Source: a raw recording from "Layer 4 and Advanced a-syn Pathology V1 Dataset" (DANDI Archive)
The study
Alpha-synuclein preformed fibrils, which seed Lewy-like aggregates, were injected into mouse primary visual cortex (V1), and neuronal calcium was imaged there in vivo: layer 4 at 3-6 months after injection, and another mouse line at a later stage.

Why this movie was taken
It is one of many recordings collected to follow V1 activity after injection, and was not chosen for what it shows. It is a spontaneous activity run (no stimulus is stated) in live Scnn1a-Cre:GCaMP8s mouse 1780, 3 months after injection, 300 µm deep. The file does not say whether this mouse got fibrils or was a control. Two-photon imaging of GCaMP8s, targeted mainly to layer 4 excitatory neurons; it brightens when they fire and does not label aggregates. Left: fluorescence, fixed contrast. Right: same field, dF/F against each pixel's 30th percentile in this clip, black 0% to white +79%; fine speckle is noise, embossed edges are tissue motion. Imaged at 10 Hz, 4 raw frames averaged per movie frame (about 0.4 s); 150 frames, 0-59.6 s, from raw frames 509-1108 of 3000. Rigidly aligned, smoothed and downsized; no bleaching correction stated. Scale not recorded; picture may be rotated or mirrored.

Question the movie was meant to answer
Which cells in this field change in calcium signal without a stated stimulus, when, how often, and together or separately?

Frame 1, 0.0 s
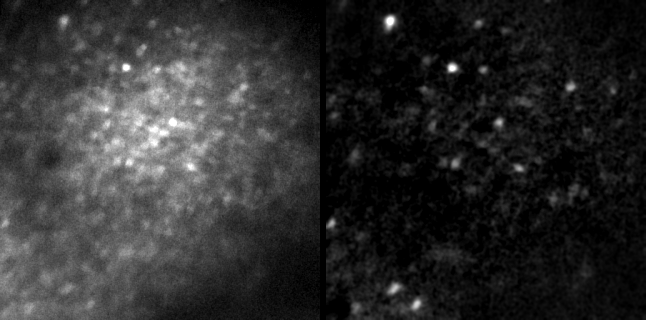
The layer 4 excitatory neurons of this mouse's primary visual cortex form a dense sheet of small, rounded cell bodies, seen here through haze that probably comes from labelled dendrites, axons and out-of-focus cells. In a healthy cortex these neurons receive visual input from the thalamus, excite one another locally and pass activity mainly to layer 2/3, while inhibitory neurons, not targeted here, keep their firing sparse. When a neuron spikes, calcium enters through voltage-gated channels, GCaMP8s binds it and brightens, then dims as the cell clears the calcium. Alpha-synuclein aggregates could disturb synapses or excitability, but this mouse's fibril status is unknown and the reporter does not show aggregates, so the movie probes only ongoing activity without a stated stimulus.

At the start the population is sparsely active. About ten compact, soma-sized spots stand clearly above their own baselines, two of them very strongly, while most visible neurons stay near theirs. The active cells are scattered among quiet neighbours, with no patch or field-wide rise, so this moment looks like separate cells firing rather than a synchronous event. A single frame cannot show when each rise began. A neuron bright in raw fluorescence need not be active, since resting brightness also reflects how much indicator it expresses.

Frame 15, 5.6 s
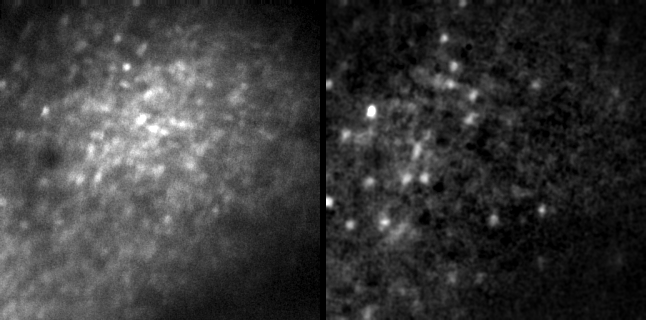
The active set of neurons has largely turned over. Most cells lit at the start fade within about four seconds, probably as firing slows or stops and calcium is cleared; the strongest one holds until about 2.4 s, then loses about two-thirds of its signal by 3.6 s, while the other very bright cell subsides earlier but stays somewhat raised.

Replacements arrive in steps. A central pair switches on by 2.8 s, during a field-wide rise of about a tenth that starts at 2.4 s and has mostly gone by 3.2 s. A neuron near the left edge follows by 3.6 s, then about ten scattered cells between 3.6 and 4.8 s, mostly in the left half, while the diffuse signal climbs again. Shared recurrent, thalamic or arousal-related drive could recruit them together. However, small soma-sized spots now fall below baseline, so the brain may also have moved in depth, swapping cells in and out of focus. Differing time courses favour real firing in some: one new cell keeps brightening to 5.6 s while its neighbour dims.

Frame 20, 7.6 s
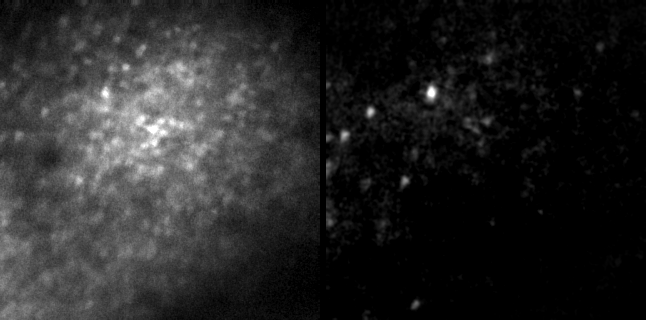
The broad episode of activity peaks near 6.0 s, when about twenty neurons stand out, and then ends. Most neurons recruited around 4 s, along with the diffuse signal between them, fade mainly between 6.4 and 7.6 s, leaving only a handful above baseline. Recurrent excitation and shared input may have waned, letting the cells clear their calcium. The right and lower field also sinks below its own baseline while streaky edges betray movement at 6.4 and 7.2 s, so motion probably contributes to this near-uniform drop.

Individual timing argues for real firing in the exceptions. The neuron that was outlasting its neighbour peaks around 6.0-6.4 s, then decays; a cell near the left edge peaks at 6.4-6.8 s. The brightest cell peaks at 5.6 s and falls steadily, to little more than a third by 7.6 s, as expected if its spiking stopped and calcium cleared. Against the falling background, another neuron shows a faint rise at 7.2 s and is the brightest by 7.6 s, probably a new burst of spikes. Its neighbours stay quiet, so firing is again sparse and staggered.

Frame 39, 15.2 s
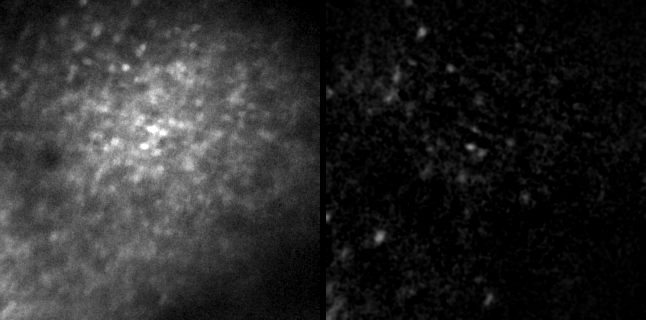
The layer 4 population passes through a lull, then a brief second wave of activity, then returns to scattered firing. The decline noted at 7.6 s continues: the tissue is dimmest at 10.0 s, about 16% below its usual level and lowest on the right, and only a few neurons stand out, including the earlier brightest cell, now dimming as it probably clears calcium after its burst.

By 11.2 s that cell and a nearby one brighten again, joined by a left-edge neuron, several cells between and around them, and a diffuse rise. Grouped recruitment suggests shared recurrent, thalamic or arousal-related input, with labelled processes adding to the haze. Paired bright and dark edges show some movement too.

Most of this wave is gone by 12.8 s. Another neuron then peaks as the strongest in the field, with one or two weaker cells active elsewhere, and decays over about 2.4 s, too selectively to be a field-wide shift. A second dip at 13.6 s reverses by 14.8 s, when a central cell and one in the lower left strengthen. Firing is again staggered.

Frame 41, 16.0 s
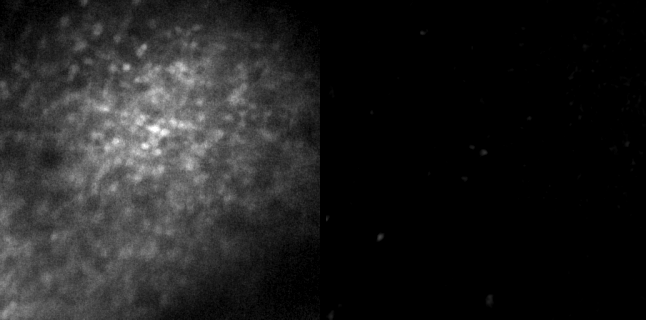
The layer 4 population drops into another lull, with most scattered activity fading within 0.8 s. Signal between the neurons sinks below baseline along with the cell bodies, most sharply in the left and central tissue and less at the right margin. Less firing in local dendrites and axons could remove this diffuse signal as calcium clears, but so broad and quick a fall, shared by active and quiet cells, also fits a change in brightness common to the whole field, so it cannot be read as every cell falling silent. The resting cells keep their pattern and contrast, which gives no sign that a different plane has come into focus.

Against that drop, individual neurons keep their own timing. In the central pair, one cell leads at 15.2 s and dims, while its neighbour holds up better and is the brighter by 16.0 s. A cell just below them peaks weakly at 15.2 s and fades more slowly than the tissue around it, perhaps after a short burst. The lower-left neuron also dims but remains among the strongest, suggesting continued firing or incompletely cleared calcium.

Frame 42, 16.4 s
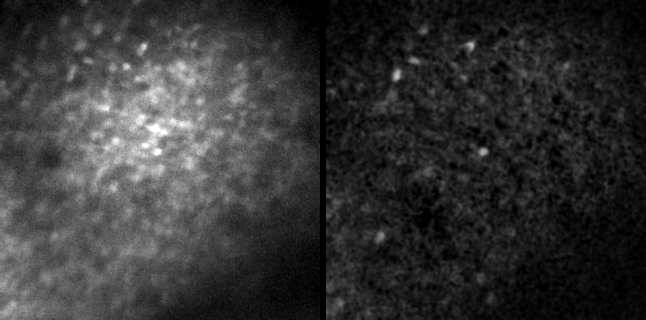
The layer 4 lull breaks within one movie frame: tissue across the field regains about a fifth of its brightness, and a few neurons rise well beyond it. At least three cells in the upper left, barely above baseline or below it at 16.0 s, are now among the strongest. Bursts of spikes could raise GCaMP8s signal this fast, and near-simultaneous onset in separate cells suggests shared recurrent or thalamic input.

The diffuse return could come from renewed activity in dendrites and axons, whose signals are strong with this indicator family [PMC10060165]. However, only about four cells stand out from their surroundings, so this jump looks more like a brightness change common to the whole field than mass recruitment. Quiet cells keep almost the same pattern, so a swap of focal plane is not needed to explain it, though the field does shift slightly. The preceding lull was therefore probably not pure neuronal silence.

In the central pair, the later neuron brightens further while its partner merges into the background, a divergence that favours its own continued firing. The lower-left neuron stays raised but gains little beyond the shared rise.

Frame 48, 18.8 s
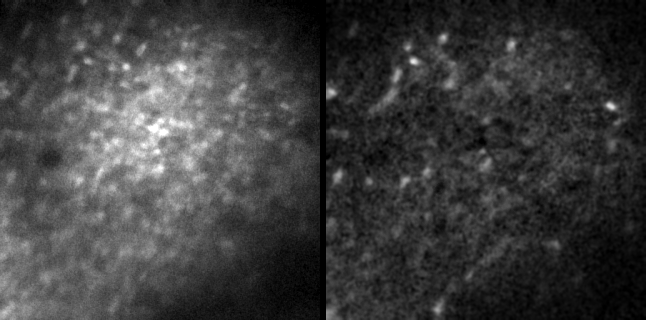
Layer 4 activity passes from a few sustained neurons through another dip to a new, broader group. The central neuron and the brightest upper-left cell peak at 16.8-17.2 s, probably from further spikes, then decay over more than a second as calcium clears. Their smooth individual courses weaken the refocusing explanation at 16.4 s for that upper-left cell; another cell recruited there fades within a frame or two. The lower-left neuron is largely gone by 16.8 s.

Background signal sinks at 17.6-18.0 s, deepest on the right, yet a right-hand neuron flares at 17.6 s, and left-edge cells become active by 18.0 s. A neighbour of the fading upper-left cell peaks at 18.4 s, so adjacent neurons fire in turn.

Signal returns first in the left and upper tissue, then widely by 18.8 s, when several scattered cells, including one near the right edge, join in. Shared drive could do this, but elongated streaks may be active processes or movement at structural edges, so a tilted focus shift remains possible.

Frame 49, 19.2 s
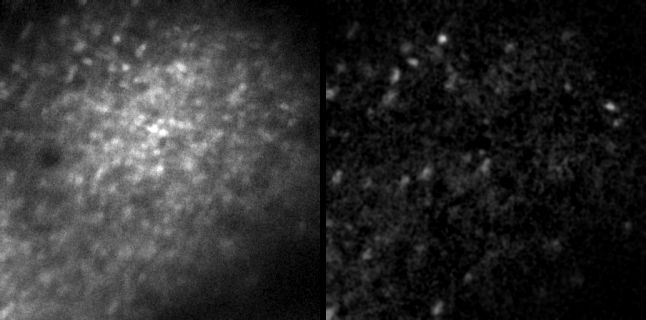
The layer 4 population falls back from the broad rise at 18.8 s to a few active neurons within a single movie frame. Diffuse signal between the cells drops by about a tenth across nearly the whole field, and the streaks at upper left and lower centre fade with it without vanishing. Calcium clearing from dendrites and axons after a brief shared drive could contribute, but so fast and even a loss also fits a brightness change common to the field, perhaps with slight movement. The upper-left streak has held the same place since 18.0 s, which suits a labelled process or a row of cells better than a passing motion edge.

The surviving cells do not simply follow the background. One neuron near the top edge brightens while a nearby cell, the stronger of the two at 18.8 s, dims, so the first probably fired again as the other cleared its calcium. A left-central neuron also holds or gains slightly, and the right-edge cell dims but remains strong. Activity is again sparse and scattered, with neurons on separate time courses.

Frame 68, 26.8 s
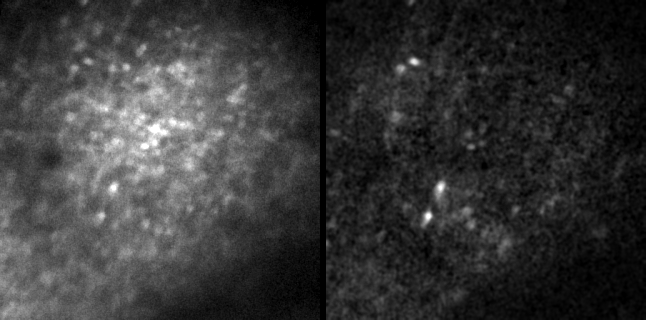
The layer 4 population falls into a deep lull, then activity settles on a few long-lasting neurons. By 20.4 s most tissue lies below baseline, yet a neuron in the lower-left corner is strongly active; its signal fades by 24.4 s, probably as firing stops and calcium clears.

By 21.6 s a left-central neuron has switched on, and it stays bright through 26.8 s. GCaMP8s usually decays well within that time, so repeated spiking is more likely than one slowly clearing burst. Its lower neighbour, barely visible at first, strengthens until both are bright. Local coupling or shared input could link them, but their staggered onset argues against a single synchronous trigger. A lasting focus shift could also hold newly visible cells in view.

Two adjacent central cells peak around 25.6 s and then weaken. An upper-left neuron that was moderately active at 19.2 s brightens again by 25.6-26.8 s, joined by its neighbour. Diffuse signal returns gradually, so recovering activity in processes or slow refocusing could both contribute.

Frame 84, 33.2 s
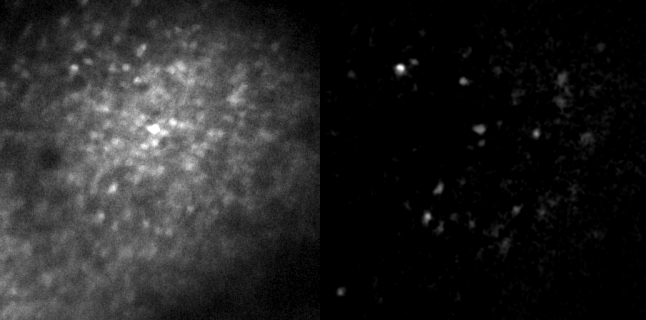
Layer 4 activity stays concentrated in a few persistent neurons, then loses much of that pattern in another broad drop. The left-central pair remains active through 32.0 s. The upper cell dims slightly around 28.0 s and regains strength by 30.4-32.0 s, while the lower one stays bright, so their signals probably reflect separately modulated, repeated spiking.

Around them, a lower-left neuron switches on at 27.2 s and fades over about three seconds, as calcium probably clears, and a loose group beside the persistent pair strengthens by 28.8 s and then weakens unevenly. Two vertically adjacent central cells also strengthen by 28.8 s but last longer: the lower is strongest near 30.4 s, while the upper dips at 31.2 s and peaks at 32.4-32.8 s. Partly shared local drive with separate timing would explain this.

Diffuse signal rises at 31.6-32.0 s and falls below baseline by 33.2 s, this time least at the right margin; the persistent pair dims with it, so the shared drop probably exaggerates their decline. Against this drop, the left-hand member of the upper-left pair, which flared at 32.4 s, remains the strongest cell while its partner stays weak, favouring a new burst in that neuron.

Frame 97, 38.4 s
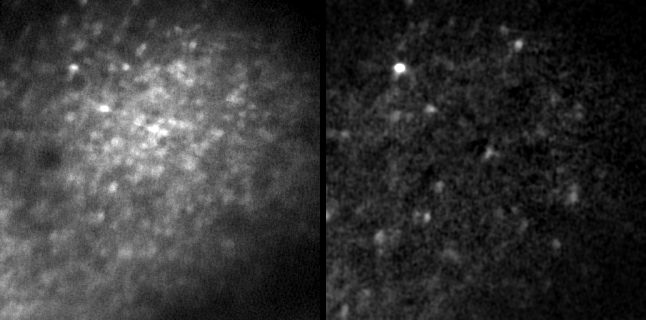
Layer 4 activity shifts from the fading left-central pair, through a deep lull, back to the upper-left neuron, then broadens across the field. The pair's lower cell brightens sharply by 33.6 s, more than its partner, holds until 34.4 s and dims by 35.6 s, consistent with one more burst followed by calcium clearance. Both cells stay weakly raised and barely exceed the rise at 38.4 s, so their sustained firing has probably slowed.

At 35.6 s the tissue is about 13% below its usual level, and only about two cells stand out from their surroundings. The upper-left neuron weakens with it, stays low through 36.8 s, then recovers at 37.2 s and holds at 37.6 s although the tissue has sunk again. It is the strongest cell at 38.4 s. Because it leads the wider rise, a new burst is likelier than refocusing alone.

By 38.4 s several scattered neurons and the diffuse signal rise together, suggesting shared recurrent, thalamic or arousal-related drive. A paired bright and dark edge at one central cell, however, betrays movement, so some of this recruitment may be apparent.

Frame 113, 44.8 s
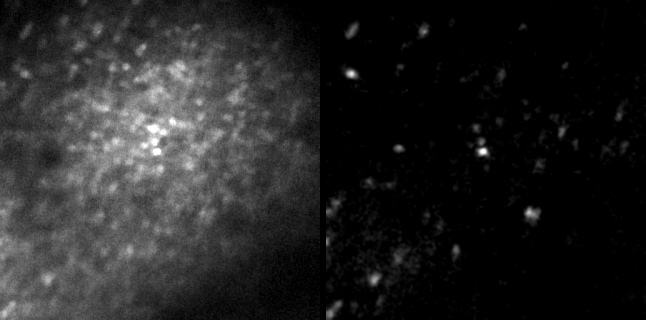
Layer 4 activity passes along a succession of neurons while the diffuse signal rises and falls on its own schedule. The upper-left neuron stays strong to 40.4 s, then fades over about two seconds as calcium probably clears. A cell below it and a neighbour join by 38.8 s. After the wider rise has collapsed at 39.6 s, the left-central pair lights up again at 40.0 s, and a lower-left neuron that had been active since 38.4 s peaks around 40.4-40.8 s. These cells therefore probably fire partly on their own inputs.

Diffuse signal returns from 40.0 s and peaks at 41.2 s, one of the strongest field-wide rises so far, with about fifteen neurons standing out, so shared drive is plausible; it stays high to 43.2 s. A different left-sided neuron and two neighbours on the right switch on around 42.0 s, then decline unevenly.

At 43.2 s a central neuron and one near the upper-left edge switch on together, and both outlast the drop below baseline at 44.8 s; cells at lower left and below centre join by 44.0-44.4 s. Spiking probably drives them, but tissue around the central neuron was below baseline at 40.8-42.8 s, so refocusing may exaggerate its onset.

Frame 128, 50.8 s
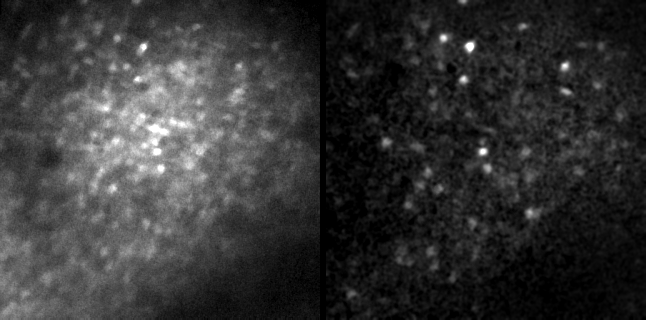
Layer 4 activity rides out another dip and then settles into a more stable pattern, carried by a few neurons on separate schedules. At 45.6 s nearly all tissue falls below baseline, yet the central neuron stays visible. It is bright again by 46.8 s and remains so through 50.8 s, about seven seconds after switching on. Repeated spiking explains this better than slow calcium clearance, and its persistence through changing diffuse signal makes refocusing a less likely cause.

By 46.8 s a neuron at upper right has flared, then declines over about four seconds, probably as firing slows. A lower-left neuron lit at the same time lasts to 49.6 s but is nearly gone by 50.8 s.

Three upper neurons strengthen unevenly: one dims at 49.6 s, then becomes the strongest by 50.8 s, probably after a new burst. The central neuron's left neighbour fades as another just below it lights up, so even adjacent cells fire at different times, despite a modest shared rise.

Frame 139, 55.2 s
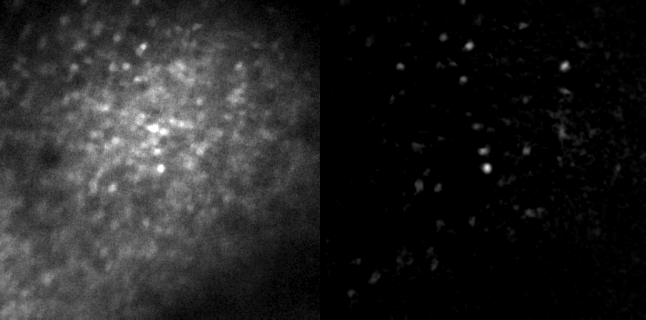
In the central pair, the lower neuron joins the upper one, and both stay strongly active before another broad drop. The lower cell brightens sharply by 52.4 s and is at or near the display limit through 54.8 s, probably from a train of spikes, while the upper one holds nearly steady to 54.0 s and then weakens. Their onsets and declines differ, so these near neighbours follow partly separate schedules.

Other neurons take shorter turns. A lower-left cell flares by 52.4 s, then fades over about two seconds as calcium probably clears. The upper-right neuron, which had been declining, brightens again by 53.2 s, followed at 53.6 s by the cell below it, suggesting local shared input. The upper trio mostly weakens, though one member revives around 53.2-54.0 s, and a cell to their left peaks around 54.4 s.

The diffuse signal rises with these events and peaks at 54.0 s, about a tenth above its usual level, when some twenty cells stand out at once. By 55.2 s nearly all tissue is below baseline, least on the right, yet the recently active cells remain visible, dimmed together. Quiet and active cells lose brightness alike, so a shared brightness change added to falling activity fits better than simultaneous silencing.

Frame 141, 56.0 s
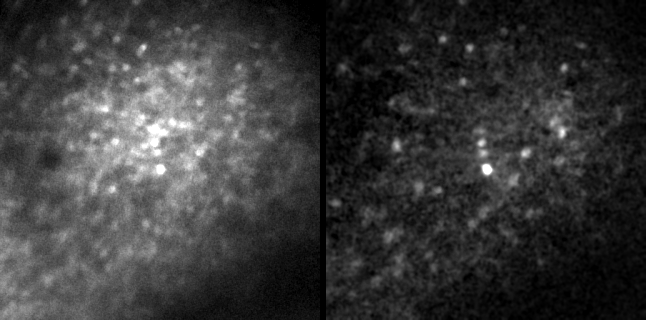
The layer 4 population climbs out of the dip within 0.8 s, while individual neurons diverge. Diffuse signal returns first on the right and around the centre at 55.6 s, then across most of the field by 56.0 s. This order could reflect spreading activity in labelled processes. However, the cells shift slightly together at 55.6 s, and quiet cells brighten along with active ones while keeping the same pattern, so a brightness change common to the field, perhaps tied to movement, explains much of the rise at least as well.

The lower cell of the central pair, already the strongest neuron at 55.2 s, brightens back to the display limit, so continued spiking is likely but a fresh spike train cannot be separated from the shared rise. Its upper partner gains no more than the surroundings, while a cell just above that partner switches on and overtakes it by 56.0 s. A left-central neuron and cells to the right also strengthen, perhaps through shared drive. The upper-right neuron dims against the rising background, probably clearing calcium after its earlier burst, which a field-wide brightening would not explain.

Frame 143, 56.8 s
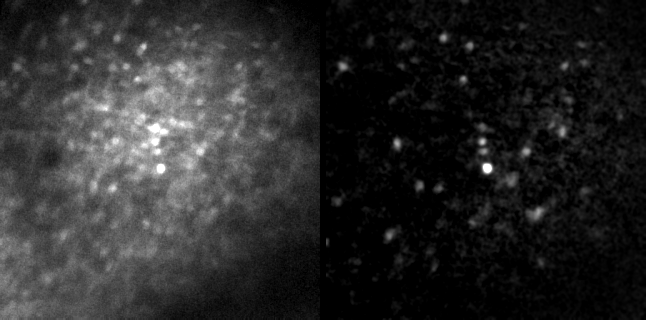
The layer 4 population drops back to sparser activity. Signal holds at 56.4 s, then between 56.4 and 56.8 s the tissue between the cells loses about a tenth of its brightness, falling lowest on the left and staying near its usual level on the right. The cells hardly move in this step and more than ten still stand out, so the loss is better read as fading signal in labelled processes or a common brightness change than as broad silencing.

Several neurons keep their own timing. The lower central cell stays strongest, at the display limit, so continued spiking is likely but any further rise cannot be judged; the two cells above it remain moderately active. The left-central neuron and one right of centre peak around 56.0-56.4 s, then dim, partly with the shared drop. A neuron near the upper-left edge strengthens at 56.4 s and holds, probably after a burst. Below and right of the central group, a broader, irregular patch brightens against the falling background, perhaps adjacent cells or an out-of-focus neuron firing.

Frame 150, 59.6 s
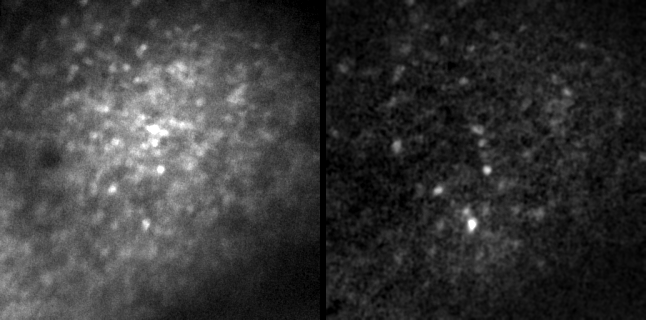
Layer 4 activity passes from the lower central neuron to a small group below and to its left. By 57.6 s a left-hand neighbour, at the position of the upper cell of the earlier left-central pair, brightens sharply and two adjoining cells below strengthen, so local coupling or shared input may have recruited all three. The lower central neuron leaves the display limit and declines through 59.2 s, probably clearing calcium as its spike train slows; the broad patch to its right also fades.

Tissue between the cells sinks below baseline from 58.4 to 59.2 s, least on the right, then recovers by 59.6 s. The lower of the two adjoining cells jumps far beyond that recovery to become the strongest, probably with a new burst, while the left-hand neighbour gains little and the lower central neuron barely changes.

Over the minute, individual neurons mostly fire at separate times, some in brief turns and others for many seconds, with occasional loose groups. More neurons are active when the whole field is bright, so the slow swings probably include shared activity, while the abrupt jumps look more like a brightness change common to all cells. None of this reveals fibril status.

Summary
Layer 4 excitatory neurons receive thalamic input and excite one another locally. Their spikes admit calcium, which GCaMP8s reports. In this run, small, changing sets of neurons fired against a repeatedly rising and falling diffuse signal.

About ten scattered cells were active at 0 s. A mostly different group joined by 4.8 s and numbered about twenty at 6.0 s, then the field sank to a low at 10.0 s. A second wave came at 11.2 s, and a sharp drop at 16.0 s reversed by 16.4 s. From 21.6 to 32.0 s a left-central neuron stayed active, joined by its lower neighbour. The upper-left neuron was prominent at 32.4-33.2 s and 38.4-40.4 s, and a strong field-wide rise peaked at 41.2 s. A central neuron was active from 43.2 s to about 57 s, with the cell just below it strongest at 52.4-54.8 s and 55.6-57.6 s. About twenty cells were active together at 54.0 s. By 59.6 s a neuron farther below led.

The tissue swung between about 16% below and 12% above its usual level, with dips including 10.0, 16.0, 20.8, 35.6, 45.2 and 55.2 s.

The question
Partly answered. About a hundred sites across the field change without a stated stimulus. Roughly half have one clear episode in the minute and most others two or three, typically lasting about two seconds but sometimes over ten. The sparse sets at 0, 26.8 and 50.8 s scarcely overlap, while the set at 59.6 s shares several cells with the latter two. Some neurons recur: the upper-left one near 26.8, 32.4 and 38.4 s, and the left-central pair at 40.0 s, with its upper cell again at 57.6 s.

Most timing is separate, and pairwise correlations are weak. Yet the number of active cells, from none to about twenty, rises and falls with the diffuse signal more than chance predicts, even after correction for brightness changes common to all cells. Some activity is therefore shared. The abrupt single-frame jumps, as at 16.4 s, lose their link to cell number after that correction, so they need not be synchronous firing. One clip gives too few repeats for reliable event rates.

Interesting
First, some neurons stay bright for ten seconds or more (21.6-32.0 s, 43.2-57 s). This could mean prolonged spiking from recurrent drive or raised excitability. I am fairly confident the signals are sustained, but not of their cause. In another fibril model, layer 2/3 neurons of somatosensory cortex were more active and more synchronous nine months after injection [PMC8643497], but this mouse's treatment is unknown. Deconvolved traces, targeted recordings and comparison between known fibril and control mice would test it.

Second, near neighbours sometimes fire in sequence, as in the group at 57.6-59.6 s, and the central pair overlapped at 52-54 s. Across all active cells, however, close pairs are no more correlated than distant ones, so chance or input shared across the field explains these cases as well as local connections do. My confidence in a local link is low. Test lagged correlations over the full run, then stimulate single cells optically.

Third, the broad swings. Quiet cells keep their pattern and contrast through the dips, and no side is consistently spared: the right is dimmest at 10.0, 20.8 and 45.2 s, the left at 16.0, 33.2 and 55.2 s. That makes a fixed tilt of focus unlikely. Coherent neuropil activity, known over at least 200 µm in layer 2/3 of V1 [PMC5519560], and an intensity change from small axial shifts or the optics remain. Other runs from this dataset swing similarly. Add a calcium-independent reference label, image several depths rapidly, and track running and pupil size.

